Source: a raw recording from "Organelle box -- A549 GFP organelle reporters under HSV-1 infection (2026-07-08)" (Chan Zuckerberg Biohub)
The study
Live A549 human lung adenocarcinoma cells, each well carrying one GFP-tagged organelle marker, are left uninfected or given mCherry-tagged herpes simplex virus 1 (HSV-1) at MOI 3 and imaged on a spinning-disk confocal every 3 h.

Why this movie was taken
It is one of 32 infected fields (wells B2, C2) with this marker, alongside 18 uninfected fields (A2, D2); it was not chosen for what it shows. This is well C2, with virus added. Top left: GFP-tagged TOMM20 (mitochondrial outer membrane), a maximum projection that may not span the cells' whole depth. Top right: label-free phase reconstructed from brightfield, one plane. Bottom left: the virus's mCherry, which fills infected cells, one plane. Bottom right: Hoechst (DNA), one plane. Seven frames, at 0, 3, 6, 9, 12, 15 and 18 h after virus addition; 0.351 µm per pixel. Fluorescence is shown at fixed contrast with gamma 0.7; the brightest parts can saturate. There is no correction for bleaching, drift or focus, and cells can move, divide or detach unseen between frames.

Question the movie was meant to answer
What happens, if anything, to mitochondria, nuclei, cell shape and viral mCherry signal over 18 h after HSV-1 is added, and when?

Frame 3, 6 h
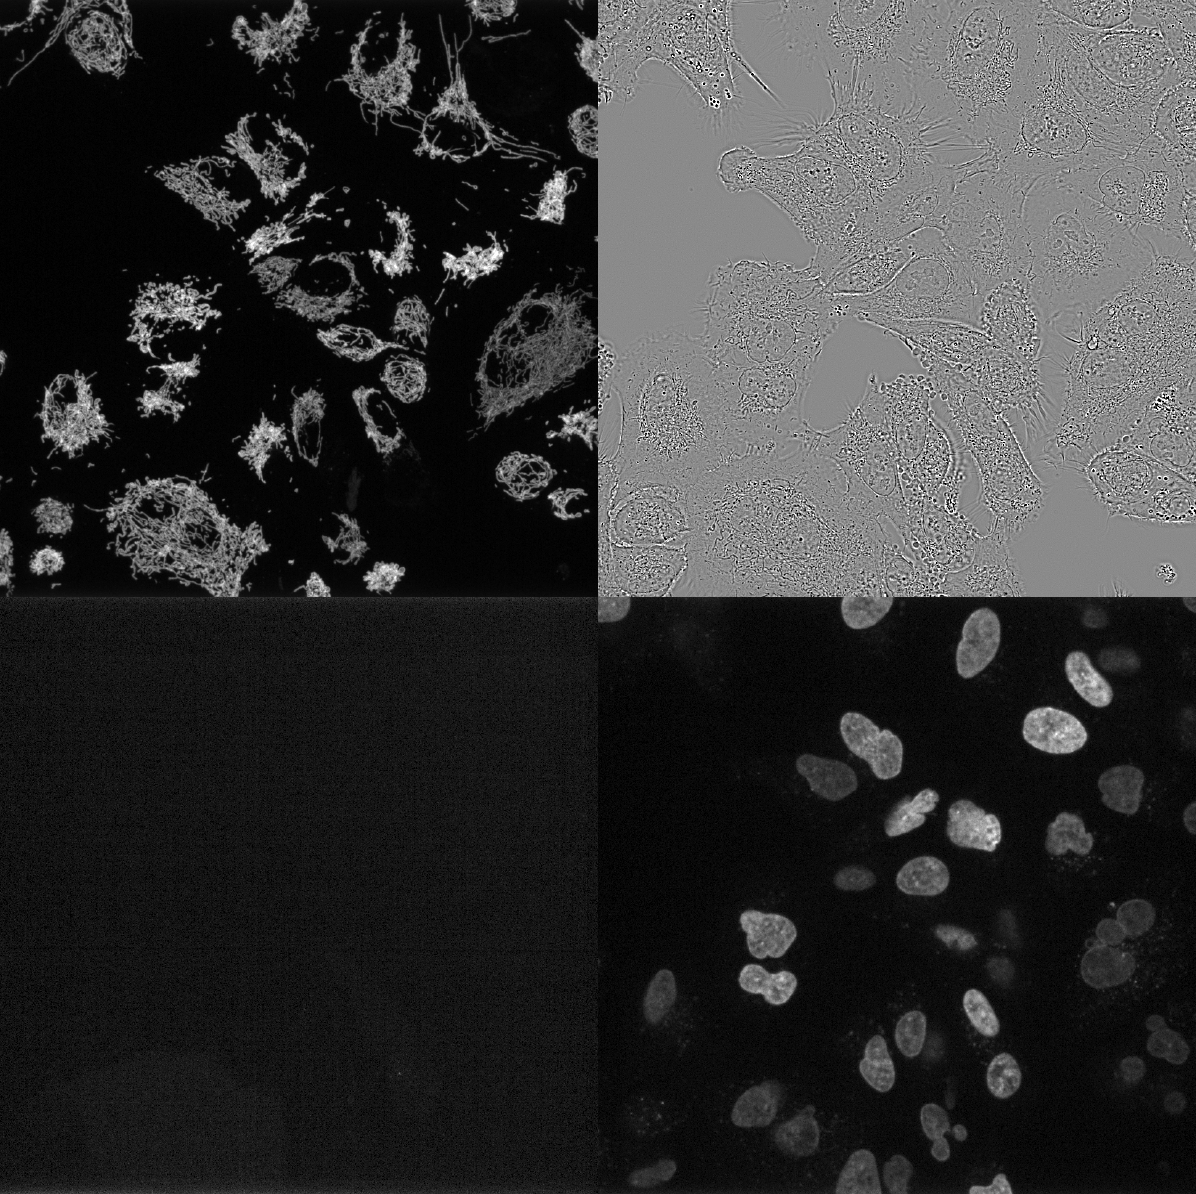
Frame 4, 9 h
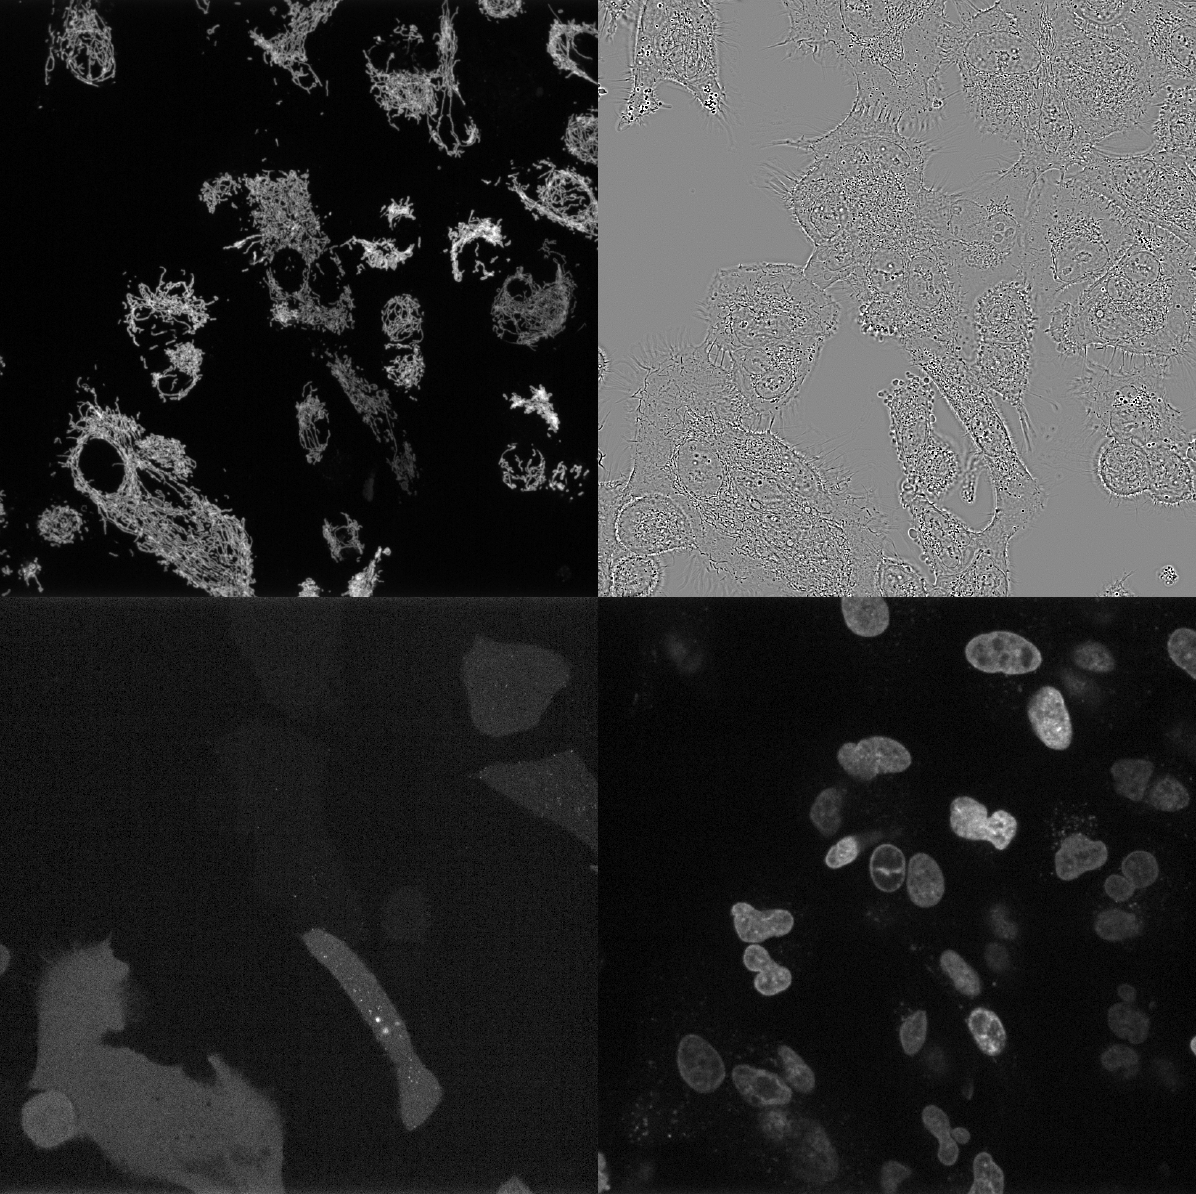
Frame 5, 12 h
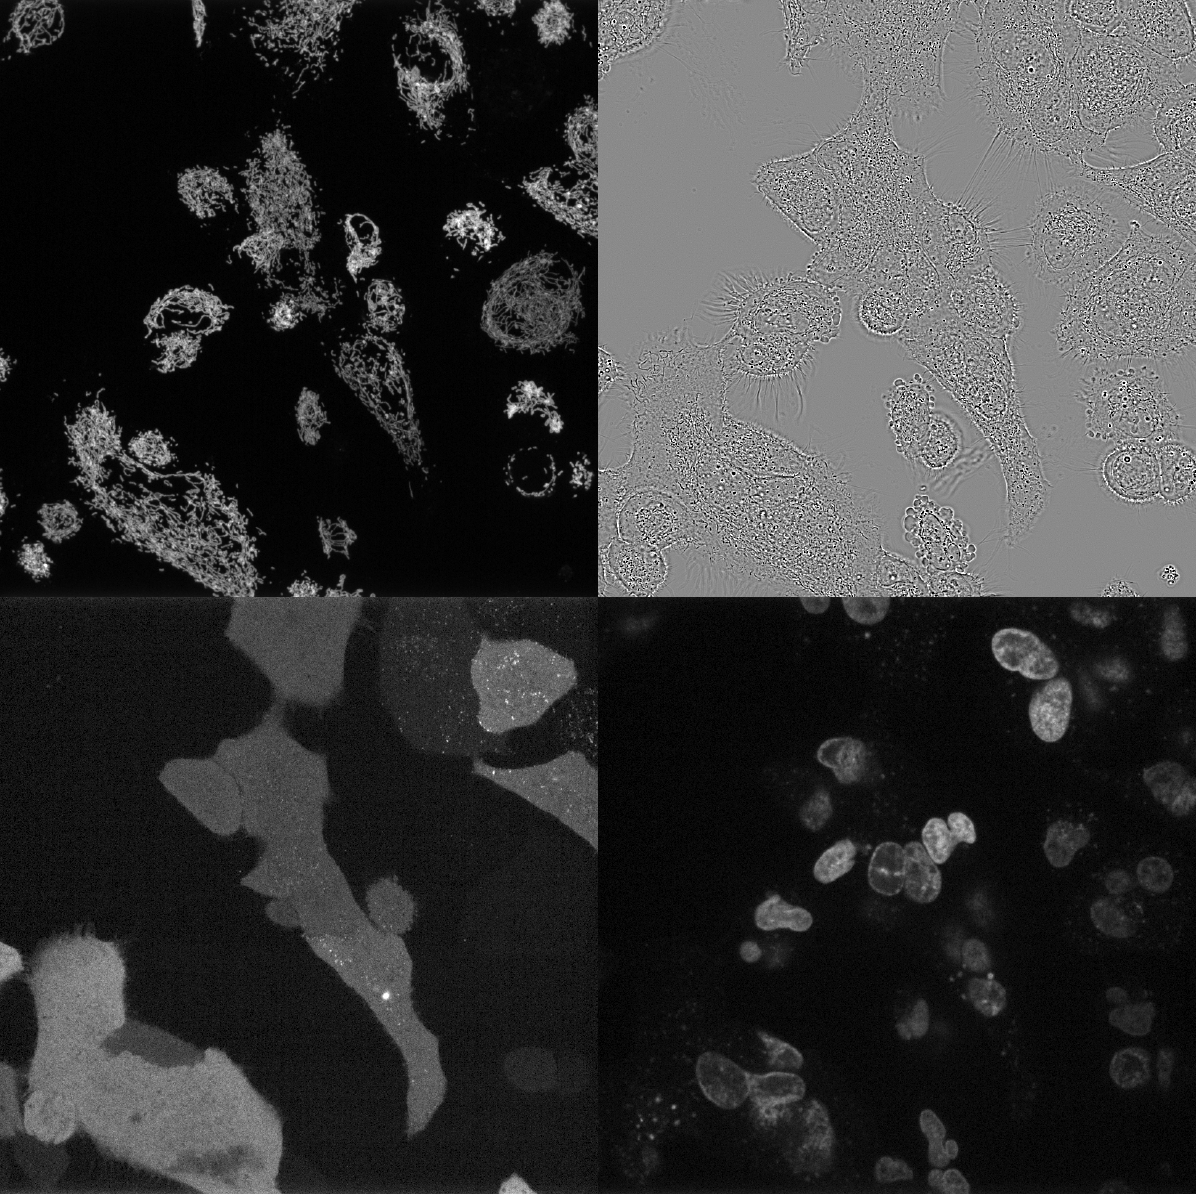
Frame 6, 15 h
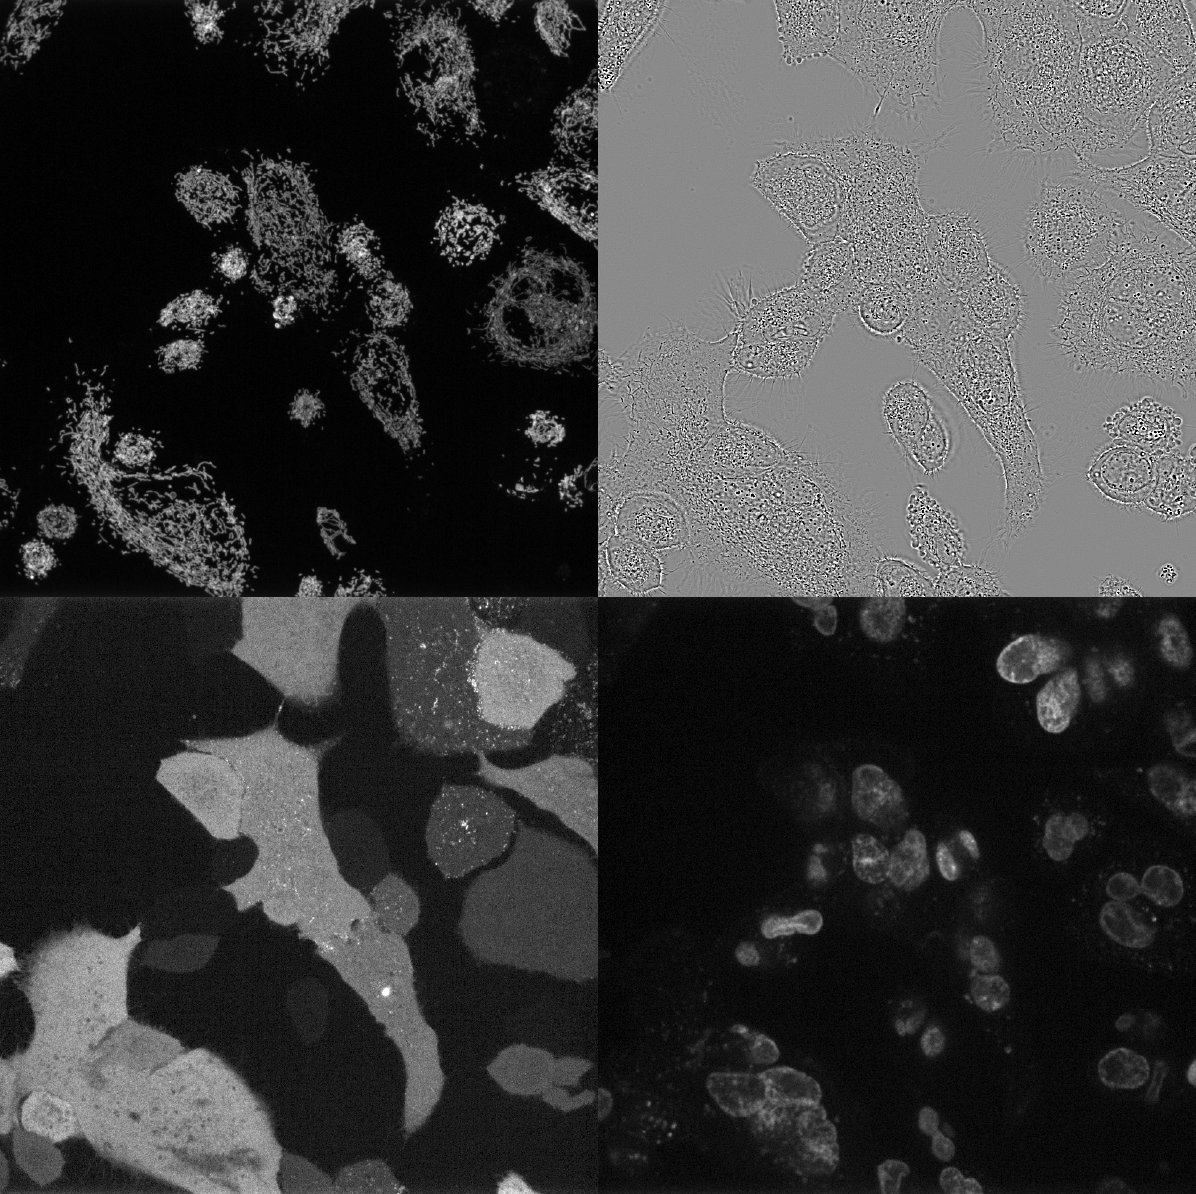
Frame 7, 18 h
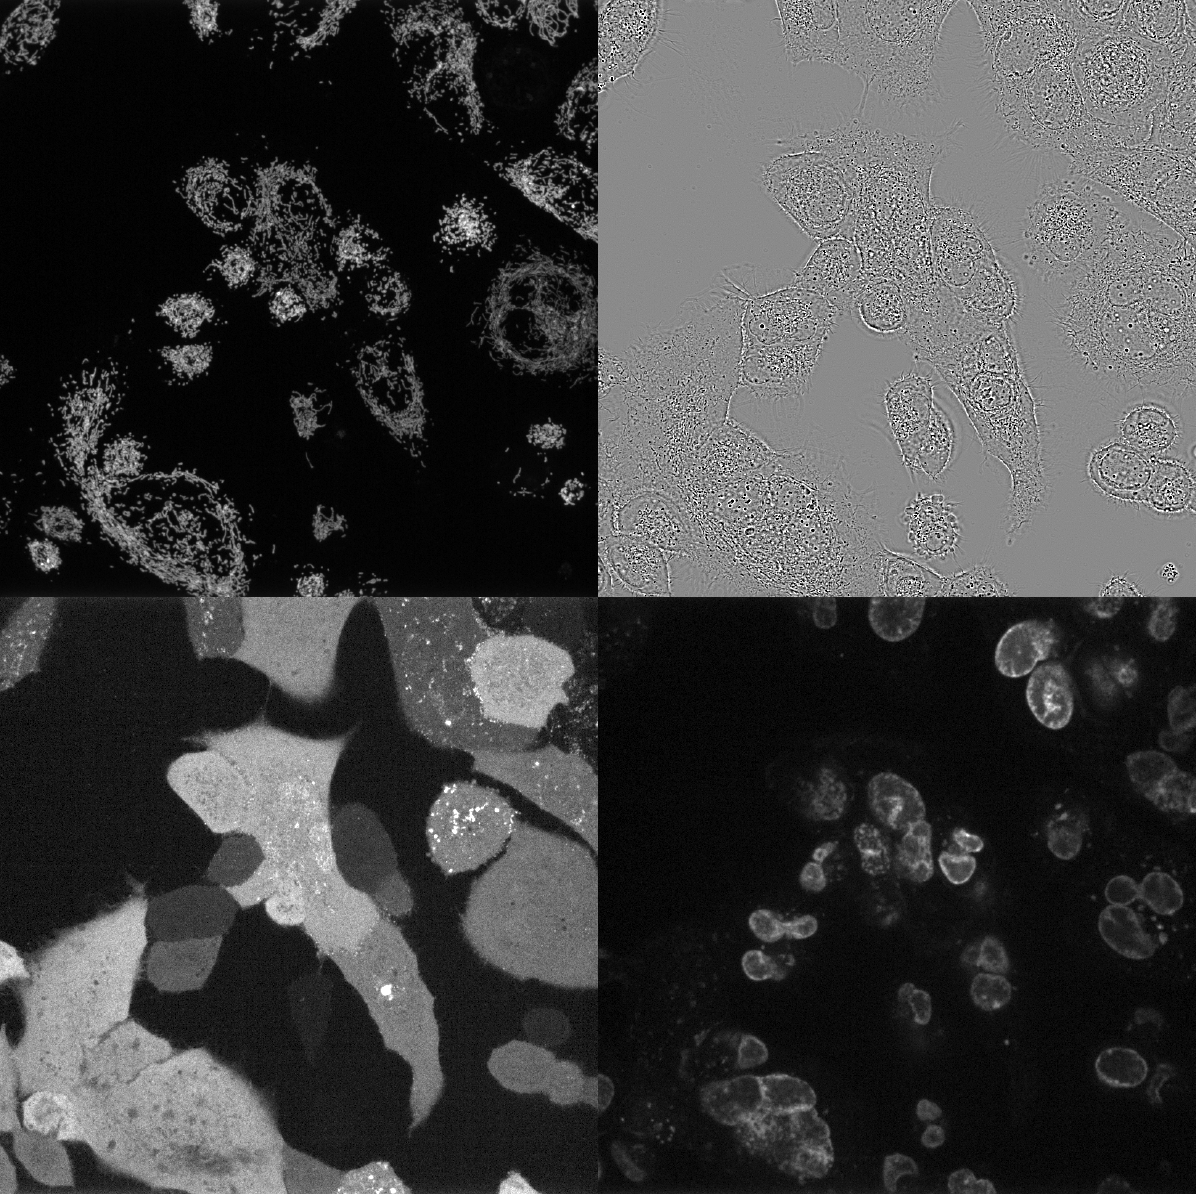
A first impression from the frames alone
Bright mCherry puncta fill a cell whose diffuse reporter is still barely above background. Seen: at 9 h the bright cell is already positive and the cell around it is near background. At 12 h the dim cell carries many scattered puncta over a very weak diffuse signal, while puncta and fine spikes crowd the bright cell's edge. By 18 h the dim cell still has a much lower diffuse level but prominent puncta. Puncta therefore do not scale with the cell's own expression. Inference: the dim cell may be taking up particles or vesicles from its neighbour, which would show donor-to-recipient transfer. Its own viral assemblies, autofluorescent lysosomes or overlap with the neighbour's processes are alternatives.

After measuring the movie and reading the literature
Dotted viral reporter in dimly infected cells
Some cells in wells given herpes virus show bright red dots over a faint red background, but dotted cells were no more often beside a brighter cell than undotted ones (8 of 19 against 127 of 285 cell images), so transfer from a neighbour is unproven.

What cannot be tested comes first. Nothing here shows a punctum crossing a border: frames are 3 h apart, mCherry is one plane, and the record does not say what it is fused to. The neighbour test I could run gave no association.

The puncta are real. The large cell wrapping the bright one is near background at 9 h, then has about 30 small puncta from 12 h over a rising diffuse signal. The same region has none at 0-6 h, cell-free background has none, and two uninfected fields have 0-3 stray spots per frame. mCherry is one slice, so projection did not make them, but a neighbour's process above or below could appear as spots. The gamma curve was undone before measuring; resizing remains. 'Barely above background' holds at 9-12 h; by 18 h the cell has over a third of its neighbour's signal.

The first reader inferred import because puncta do not scale with expression. Across cells that is right (Spearman -0.14). In this cell contrast does rise with its own signal, partly through the threshold. It is an infected cell expressing late, not an uninfected bystander.

Does a bright neighbour matter? Of 19 punctate cell-frames, 8 abut a brighter cell; of 285 non-punctate ones, 127 do. The clearest cell without such a neighbour is one in C_2_7, punctate at 9 h. Cell-frames repeat cells, so power is low.

Several results go against own production. At 15 h the dim cell's puncta lie closer to the bright cell than chance (p=0.007), though not at 12 or 18 h. Among the dimmest cells 5 of 6 punctate cell-frames abut a brighter cell, against 69 of 113 non-punctate. The excess of puncta over nuclei at 12 h disappears later and is absent in the C_2_7 cell. That cell also carried Hoechst-positive specks from 3 h, so earlier uptake is possible.

I favour own production (about 60%) over transfer (about 25%), without proof of either. Both have precedent: compartmental viral mCherry (PMC7948757), tag aggregates, lysosome-stable mCherry, and vesicle or L-particle transfer. What is left as new is descriptive: some punctate cells in all 4 infected fields viewed (one by eye only) and in neither of 2 uninfected fields. Imaging in 3D every few minutes, with lysosome and capsid stains, would decide.

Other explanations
1. Uptake of vesicles, L-particles, debris or virus: about 25% for the dim cell. For: the 15 h bias; three punctate cells around one bright cell; 5 of 6 dimmest punctate cell-frames abut a brighter one; bright-cell edge spikes. Against: no overall neighbour association (8/19 vs 127/285); no gradient at 12 or 18 h; a dim top-right cell touching the same bright cell has only 1-2 puncta at 15-18 h, although its region gave 5 spots at 12 h and may then belong to another cell.
2. Neighbour's filopodia or retraction fibres above or below: about 10%. Explains edge spikes; less readily puncta 25-32 um away. One plane cannot exclude it.
3. Autofluorescence, hot pixels, bleed-through: about 5%. Uninfected fields and 0-6 h frames nearly spot-free; no excess GFP or Hoechst contrast at dim-cell spots. Infection-induced autofluorescence is not excluded.
4. Nuclear tagged-capsid assemblies: sub-case of the best explanation; hint at 12 h only.

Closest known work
Nearest: PMC7948757 (opened, passages): eYFP-ICP0/gC-mCherry HSV-1; red gC gathers in juxtanuclear compartments then spreads, with mixed stages at one time. Same: compartmental red viral signal within infected, asynchronous cells. Differs: known glycoprotein fusion, fibroblasts. Left as new: only the description of puncta over faint diffuse signal in a subset of these A549 cells.
PMC3432071 (opened, passages): tagged VP26 can form nuclear aggregates; differs: defined capsid fusion.
PMC3931630 (opened, passages): mCherry persists in lysosomes; differs: transfected fusions, no virus.
PMC6570482 (opened, passages): single-cell variation in HSV-1 timing and level; differs: no puncta.
PMC5742154, PMC4822280, PMC7550753 (opened, passages): L-particles and vesicles carry HSV-1 products to uninfected cells. Same: proposed transfer. Differs: reviews or particle preparations/dendritic cells, not live transfer between touching epithelial cells.
PMC5923088 (not opened; abstract only): microvesicles in HSV-1 spread in oligodendrocytic cells.

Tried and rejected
- Whole-frame spot counts: 70-80 'spots' in empty frames, apparently from the bright edge strip; replaced by interior counts.
- First 18 h donor mask merged with the image; redone.
- Fixed 40-unit threshold counts shot noise in bright cells; robust SD used.
- Automatic neighbour distances failed for some cells; in a check 'nearest red' is 1.8 um for every measured cell, a mask residue, and is not used. Neighbour status rests on a check.
- Hand regions of 76 and 105 um2 give weak counts.
- Puncta colocalisation with GFP: no excess; weak because GFP is a projection.
- Tracking puncta across the border: impossible at 3 h spacing.

